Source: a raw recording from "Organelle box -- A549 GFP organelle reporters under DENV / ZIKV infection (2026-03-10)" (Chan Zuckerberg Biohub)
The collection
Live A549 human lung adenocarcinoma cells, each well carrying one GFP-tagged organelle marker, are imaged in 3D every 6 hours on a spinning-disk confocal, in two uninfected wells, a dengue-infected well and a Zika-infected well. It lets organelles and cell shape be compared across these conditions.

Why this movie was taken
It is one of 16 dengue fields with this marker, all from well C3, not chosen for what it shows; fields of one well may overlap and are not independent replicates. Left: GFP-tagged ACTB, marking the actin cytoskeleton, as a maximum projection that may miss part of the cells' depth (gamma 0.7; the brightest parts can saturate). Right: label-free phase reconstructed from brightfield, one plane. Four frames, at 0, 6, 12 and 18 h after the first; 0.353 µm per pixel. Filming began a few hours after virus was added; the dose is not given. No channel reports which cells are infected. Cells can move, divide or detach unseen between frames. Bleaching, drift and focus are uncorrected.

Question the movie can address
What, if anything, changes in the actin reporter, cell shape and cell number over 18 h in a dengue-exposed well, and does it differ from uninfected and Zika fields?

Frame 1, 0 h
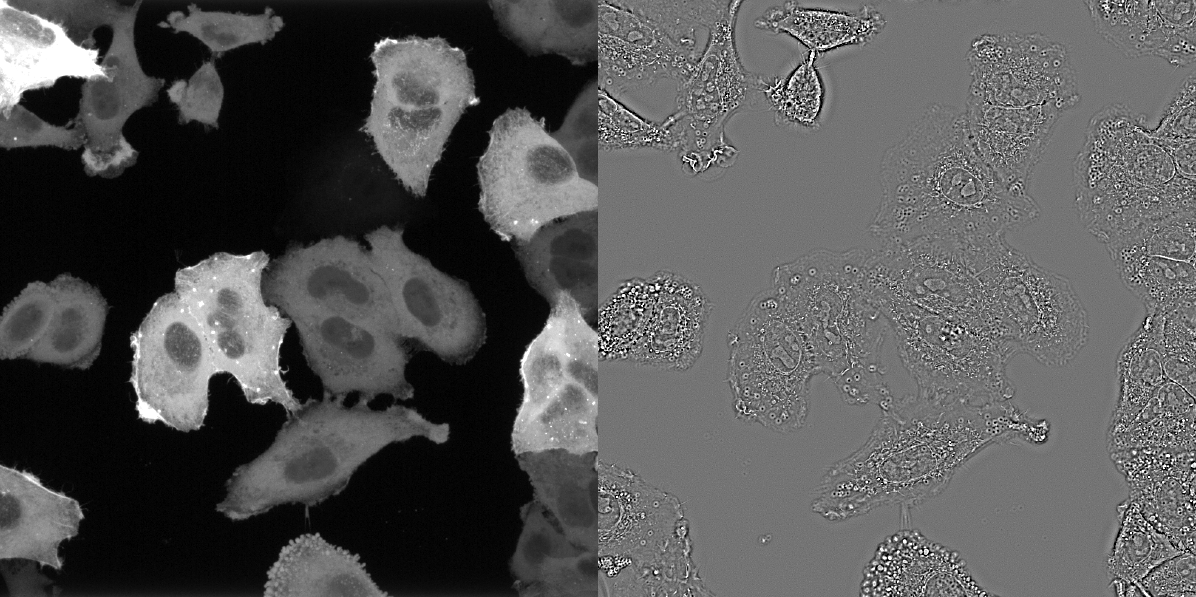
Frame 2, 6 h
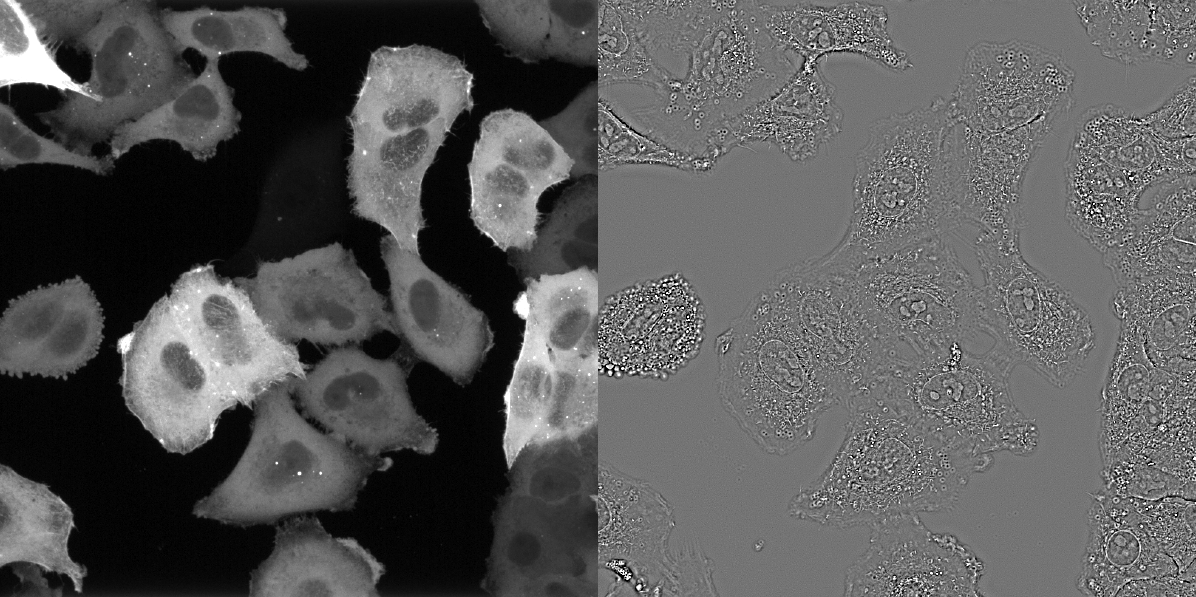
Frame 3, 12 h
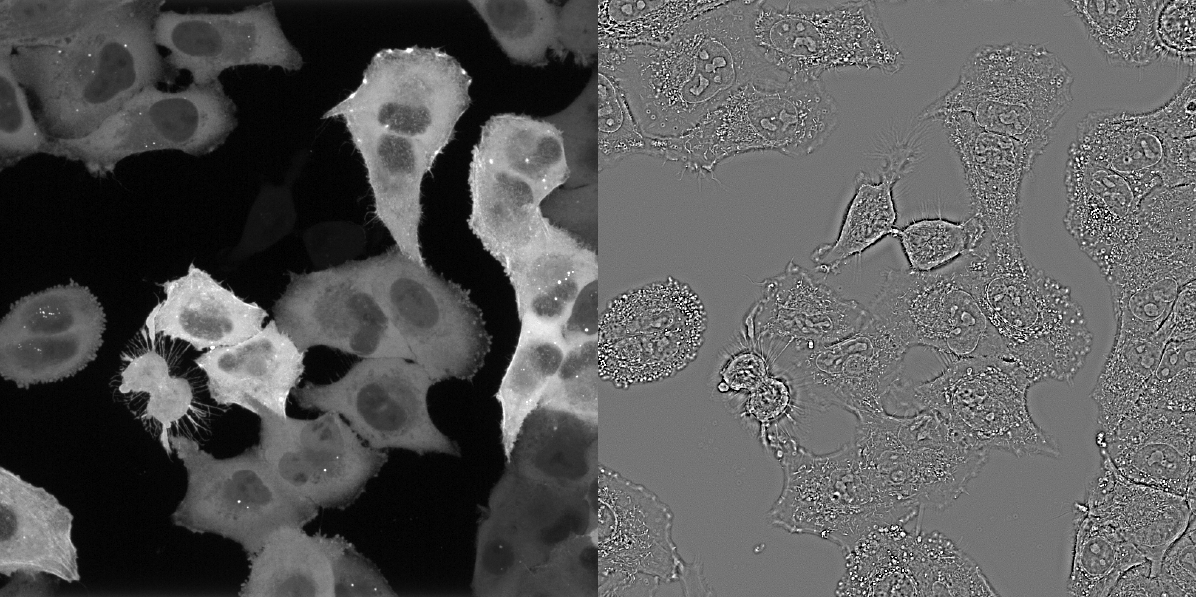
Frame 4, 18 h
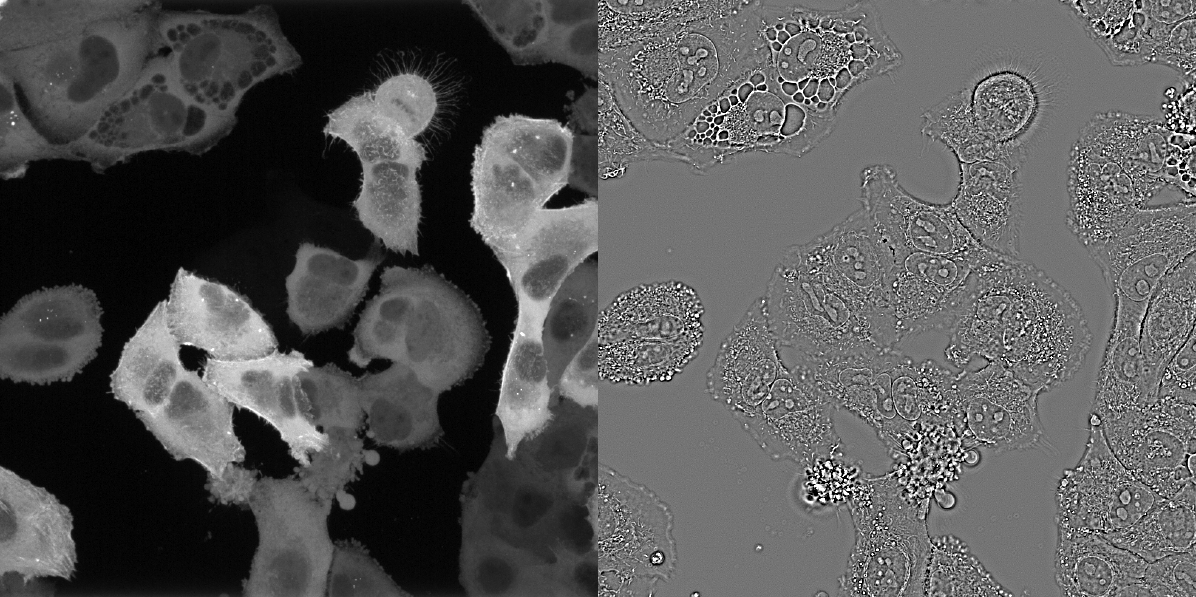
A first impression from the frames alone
Two probable sisters fill with packed vacuoles within one 6 h interval but stay spread. Seen: both cells look ordinary at 12 h. At 18 h smooth vacuoles are packed round their nuclei in both channels. The vacuoles exclude GFP-ACTB and have no obvious actin rim, and the cells keep their broad footprint, while the adjoining cell stays largely clear. Known: flaviviruses remodel ER, and Zika can cause ER-derived vacuolation with paraptosis-like death; dengue is less often linked to it. Inference: the fluid compartments are ER-derived or endolysosomal, and they enlarge fast without collapse of the cortex. Shared infection before or around division, or inherited susceptibility, could time both cells together. Infection is not shown.

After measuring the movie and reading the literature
Paired cells fill with fluid bubbles, stay spread
In a dengue-exposed dish, two linked lung cells, probably born from one division, both filled with fluid-looking bubbles within the same six hours while staying flat and attached; similar bubbles appeared in one of two other dengue-well fields and in the one Zika field examined, but in neither of two uninfected fields, too few to prove that a virus caused them.

Not tested first: no channel shows infection or vacuole origin, each virus has one well, and sister synchrony rests on one pair chosen because it showed the effect.

Seen: both of two linked cells in a dengue-exposed well turn from ordinary to foam-like between 12 and 18 h. The vacuoles are dark with bright walls in phase and dark in GFP-actin. Holes present in both channels rise from 0 to 17 and 0 to 11, while the touching neighbour goes from 1 to 0. A maximum projection can hide vacuoles but not create holes, and the single-plane phase agrees; small vacuoles at 12 h could have been hidden. Saturation is negligible and no frames repeat.

The cells stay spread: hand-drawn outlines change from 1072 to 1246 and 1034 to 997 µm². No actin rim is resolved, though a thin one could be missed. Mean GFP drops 28% and 22% in the pair but not in the neighbour, perhaps because fluid displaces cytoplasm.

The pair are probably sisters: small, bridged and equally bright at 0 h, linked at 6 h. The division was not filmed. The first reader did not report about three more vacuolated cells at the right of the field at 18 h. The timing may be field-wide rather than familial.

Elsewhere at 18 h, DENV_9 has one unmistakable foam cell and a neighbour with large vacuoles; DENV_13 has none; the Zika field has at least two vacuolated cells, with larger, paler compartments. Neither uninfected field has packed vacuoles, although both contain small vesicles and one a blebbing cell. That is 3 of 4 virus-well fields against 0 of 2 (one-sided exact p = 0.2), judged unblinded. An automated detector missed the Zika vacuoles and scored a few holes in uninfected frames, so it gives no frequencies.

Inferred: a virus-associated vacuolar effect of the paraptosis-like kind described for Zika, where vacuoles derive from the ER, about 60%. Endolysosomal or macropinocytic swelling would look the same. Well-specific stress remains possible, as does a bystander effect like that in dengue-exposed monocytes. Death of these cells was not filmed.

The record reports none of this. The nearest paper opened is the Zika ER review PMC6971992. What may be new is a dengue-exposed A549 case in a probable sister pair, but the key Zika paper could not be opened, so absence from print is weak evidence. Viral antigen, ER, LAMP1 and dextran markers, scored blind over all 16 dengue, 15 Zika and 31 uninfected fields, would decide it.

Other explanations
These overlap (origin of vacuoles versus trigger), so percentages do not sum.
1. Origin: endolysosomal or macropinocytic swelling (methuosis-like), virus-triggered or not, about 40%. For: smooth, rounded, fluid-like; A549 cells vacuolate this way with a drug (abstract only, PMC9267113). Nothing in the images decides it.
2. Trigger: well-specific or culture stress rather than virus, about 30%. For: one well per virus, last frame only, 0 of 2 control fields is weak absence. Against: seen in two differently treated wells (C3, D3).
3. Trigger: cytokine effect on uninfected bystanders, about 10%. Precedent in dengue-exposed blood monocytes through TNF-alpha (PMC8121593). Cannot be excluded.
4. Lipid droplets, blebs, multilobed nuclei, projection or focus artefact, under 2%. Vacuole interiors are dark in phase (droplets are expected bright, established knowledge); blebs are bright outpockets and occur in an uninfected field; lobed nuclei mimic holes in GFP only (DENV_13).
5. Shared timing from the field-wide time course or chance rather than kinship, about 60%. For: about three other cells, not known to be kin, vacuolated by the same frame. A younger bridged pair at 12 h in this field shows no packed vacuoles at 18 h, which is concordant but does not separate kinship from age.

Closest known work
Nearest opened: PMC6971992 (passages read): review; Zika causes extensive ER-derived vacuoles and paraptosis-like death, by time-lapse and EM, citing Monel 2017. Same: extensive cytoplasmic vacuoles. Differs: Zika, origin shown; no dengue A549 case or sister timing in the passages read. Left as possibly new: a dengue-exposed A549 case with an actin reporter, in a probable sister pair.
PMC5470047 (Monel 2017, EMBO J): tried, not in the open collection, so its dengue or A549 content is unchecked.
PMC7508361 (passages read): Zika-infected myoblasts vacuolate, paraptosis-like, caspase-independent. Different virus and cell.
PMC8121593 (passages read): dengue exposure vacuolates blood monocytes at 24 h (83% versus 24% mock), linked to TNF-alpha. Same virus; different cell, fixed stain.
PMC10754076 (passages read): flaviviruses including dengue gather ER into perinuclear replication compartments. The vacuole-free granular zone might relate, but a similar pale zone is present at 12 h and in the non-vacuolated neighbour.
PMC5850360 (passages read): Zika strain-dependent cytopathic effect; no vacuoles in passages found.
PMC13288479 (abstract only): asymmetric clustering of Zika and West Nile vesicles, including A549.

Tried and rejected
An automatic whole-field hole detector gave 10 dual-channel holes in the main field at 18 h against 0, 0, 2 before; 6 in DENV_9 at 18 h; 1 in DENV_13; but 0 in ZIKV_7, where vacuoles are visible, so it fails that positive control. In uninfected fields it gave 3 at 0 h and 1 at 18 h (un2_12) and 1 at 0 h (un1_8). It was therefore not used for frequencies; field calls rest on unblinded viewing.
Not possible: per-cell frequency (cells cropped, denominators not counted) and any test of sister synchrony (one pair, chosen because it showed the effect).
A folder 'other9' was on disk though I had not opened it; a check printed its brightness statistics, and I did not use it.

